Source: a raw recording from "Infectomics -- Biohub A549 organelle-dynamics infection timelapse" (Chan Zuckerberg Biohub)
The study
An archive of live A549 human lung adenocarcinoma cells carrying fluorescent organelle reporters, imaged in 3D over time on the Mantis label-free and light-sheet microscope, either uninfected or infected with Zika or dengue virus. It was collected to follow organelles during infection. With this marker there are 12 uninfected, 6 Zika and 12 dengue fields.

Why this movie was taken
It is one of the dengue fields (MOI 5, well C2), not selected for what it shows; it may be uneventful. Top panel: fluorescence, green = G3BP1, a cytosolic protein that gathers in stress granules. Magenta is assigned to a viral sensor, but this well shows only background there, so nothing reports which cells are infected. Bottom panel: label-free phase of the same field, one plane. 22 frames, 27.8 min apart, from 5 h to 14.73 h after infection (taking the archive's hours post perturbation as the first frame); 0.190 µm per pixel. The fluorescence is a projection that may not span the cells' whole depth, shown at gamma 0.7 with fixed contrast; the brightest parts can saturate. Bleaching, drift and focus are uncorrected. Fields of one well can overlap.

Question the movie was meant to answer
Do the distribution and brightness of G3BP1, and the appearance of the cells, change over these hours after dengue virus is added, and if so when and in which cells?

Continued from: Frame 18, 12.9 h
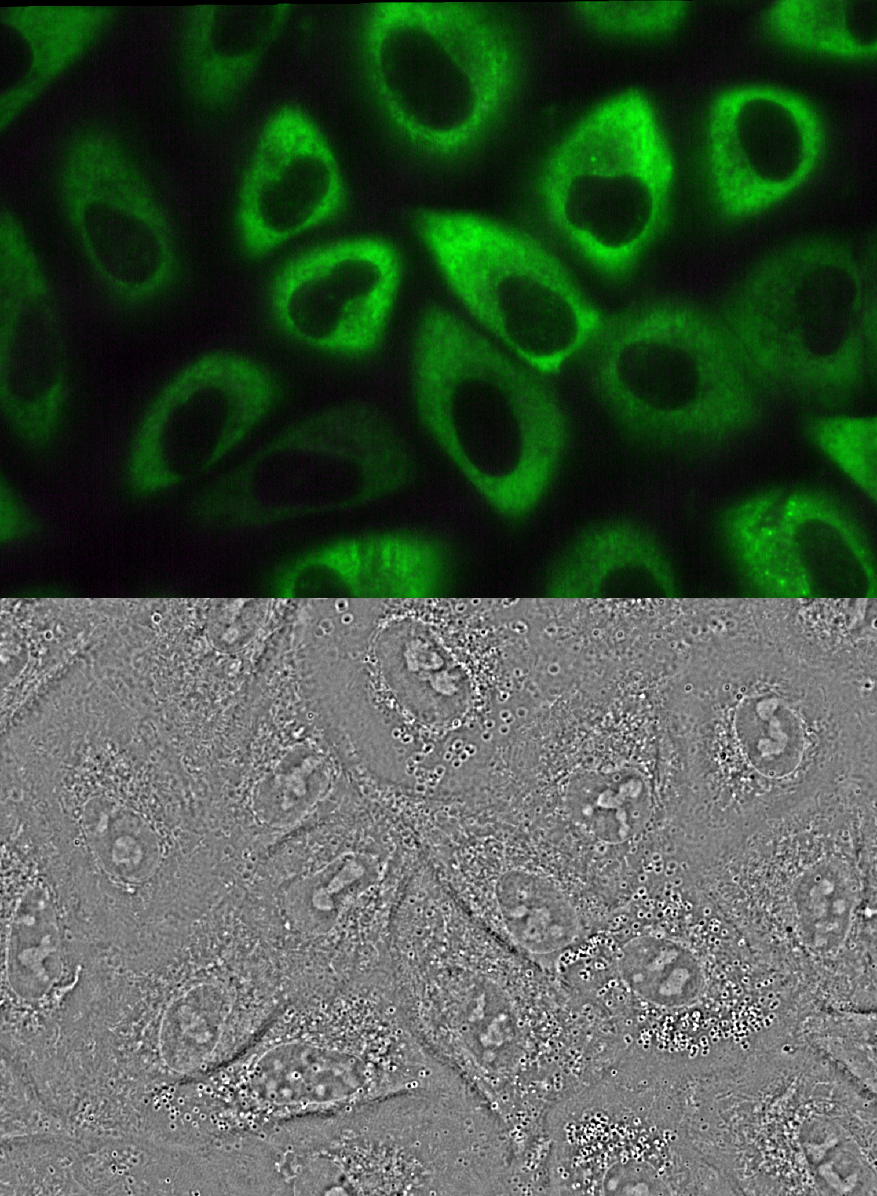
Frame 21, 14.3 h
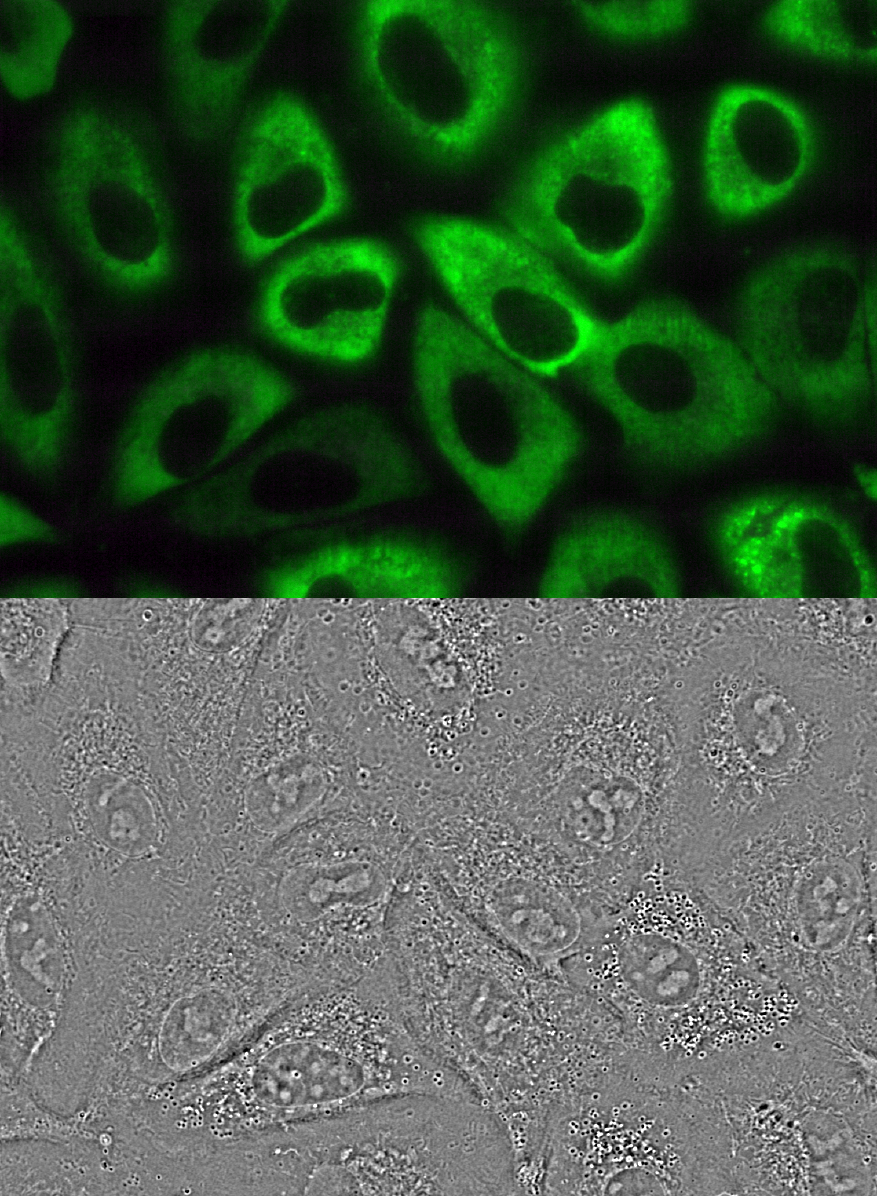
The lower-right cell's G3BP1 clustering has persisted and grown, now lasting about 2 h. Puncta were less distinct at 13.3 h, then sharpened by 13.8 h, and by 14.3 h many bright ones pack the cytoplasm beside the nucleus, around G3BP1-poor pockets. Persistence makes a passing fold unlikely and fits condensation on mRNA released from ribosomes, but the clustering stays next to the pockets, so protein aggregates or cytosol crowded between vacuoles remain possible. Its nucleus still excludes G3BP1.

A second cell now follows more weakly: in the upper right corner, the cell that rounded at 11.5 h, or its daughter, had smooth cytoplasm after re-spreading but contains fine G3BP1 puncta by 13.8 h, still present at 14.3 h. It was smooth at 11.9 h in a similarly narrow focal view, so focus alone is a poor explanation. Most other cells do not join them, and neither cell can be linked to dengue.

A fifth cell, in the upper left corner, rounded by 13.8 h, and at 14.3 h it is flattening with a G3BP1-poor nucleus returning, suggesting mitosis, although no chromosomes were visible. A G3BP1-filled process at the right border withdrew steadily, leaving thin fibres in phase, probably retraction by a motile or rounding cell.

Many cells look broader at 14.3 h, perhaps because the focus lies nearer their base. The spot above the indented nucleus is not distinct at 13.8 or 14.3 h, from dissolution or loss of focus.

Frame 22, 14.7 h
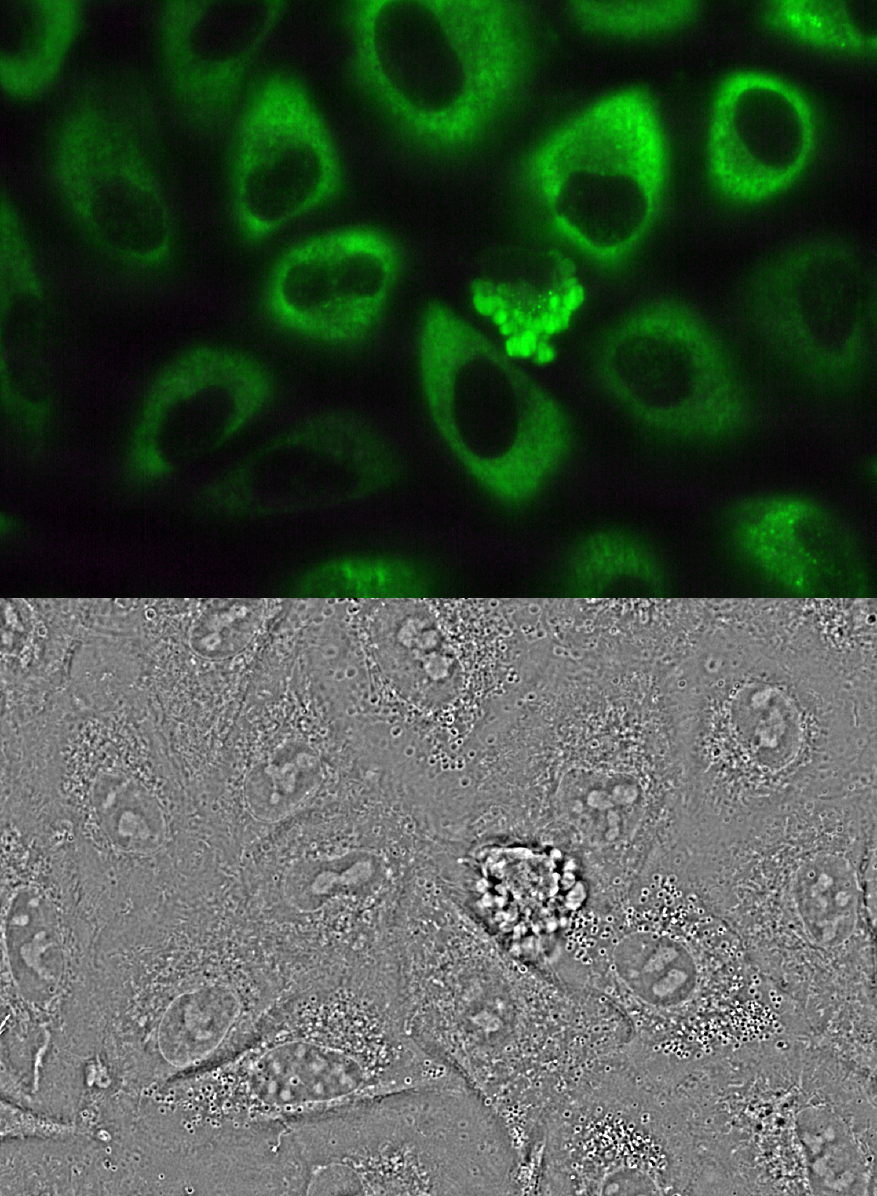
The tapered cell at the centre has collapsed and is probably dying by apoptosis, the first clear death in view. At 14.3 h it was still spread with an intact, G3BP1-excluding nucleus; within one interval it shrank into a compact cluster of rounded, refractile blebs. Caspase-activated ROCK1 probably drove the actomyosin contraction that detached the cortex and pushed out these blebs. They are packed with G3BP1, so much of the cytosol is still enclosed, which argues against outright lysis. The G3BP1-poor part may hold the nucleus, but condensed chromatin is not identifiable. Unlike the mitotic cells, it forms no smooth sphere. The blebs are not stress granules, though the fine puncta among them could be condensates or debris. Dengue, light damage and spontaneous death all remain possible.

The lower-right cell's puncta are dimmer and fewer, but many cells look narrower, so a focus shift may explain this. At the end, most cells keep G3BP1 dispersed, with no general stress-granule response.

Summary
G3BP1 is a cytosolic RNA-binding protein that condenses with untranslated mRNA when stress stalls translation initiation, so its dispersal or clustering reports a cell's stress state. In most of these A549 cells it stayed dispersed and outside the nucleus from 5.0 to 14.7 h. The largest redistributions came from mitosis. Three cells were caught with probable metaphase plates (5.9, 7.8 and 10.1 h), when nuclear envelope breakdown let G3BP1 mix into the nuclear space. A nucleus excluding it was back within one 28-minute interval, and daughters then flattened. Two border cells rounded and re-spread, probably also dividing (about 11.5 and 13.8 h). By 12.4 h a daughter of the first division gathered G3BP1 into puncta beside G3BP1-poor pockets; these were strongest at 14.3 h and dimmer at 14.7 h. By 13.8 h the re-spread upper-right cell also held finer puncta. Between 14.3 and 14.7 h the tapered central cell collapsed into G3BP1-filled blebs, probably by apoptosis.

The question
The movie answers partly. Most cells show no lasting change in G3BP1 distribution. The exceptions are the dividing cells, the lower-right cell with puncta (from 12.4 h), the upper-right cell with weaker puncta (from about 13.8 h) and the dying cell (14.7 h). The field's mean signal is over a third lower at 14.7 h than at 5.0 h, but only about 15% lower at 14.3 h, and one uninfected field dimmed by about a quarter, so focus and bleaching could account for much of it and it cannot be read as G3BP1 loss. Most cells remain attached with intact nuclei and distinct nucleoli. Two uninfected fields also showed divisions and beaded cell margins, but by eye no cell filled with bright puncta. In another dengue field of this well, one cell abruptly formed bright puncta at 12.9 h; in a well carrying the viral sensor, a cell with bright nuclear sensor signal, probably infected, had them by 12.9 h. This makes a late stress-granule response to dengue in a few cells plausible, but the sample is small and infection is unmarked here. Absence of granules elsewhere could mean viral suppression, which flaviviruses including dengue can exert [PMC4996823], little stress or little infection.

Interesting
1. The lower-right cell formed puncta about 6 h after its division, and the upper-right cell about 2 h after rounding, while most neighbours did not. They could be stress granules, aggregates or, in the first cell, cytosol crowded between vacuoles. I am fairly sure clustering occurred in the first, less sure in the second, and unsure what it is. Test: stain eIF3, poly(A) RNA and dengue double-stranded RNA, and dissolve granules with cycloheximide.

2. Refractile bodies, packed to one side of a cell at 5.0 h, surround its nucleus by 10.1 h, and the cell below gains a dense cluster. This could be transport or growth of lipid droplets, which dengue can exploit. The rearrangement is clear; the identity and cause are not. Test: a neutral-lipid dye with LysoTracker, in infected and uninfected cells.

3. The cell that died was among the brightest for G3BP1. Its fine puncta came and went from the start without a sustained rise before death, so they give no clear warning of it. Reporter load or earlier stress might have sensitised it, but one death is weak evidence. Test: relate reporter level, puncta and caspase-3 activation across many infected and uninfected cells.

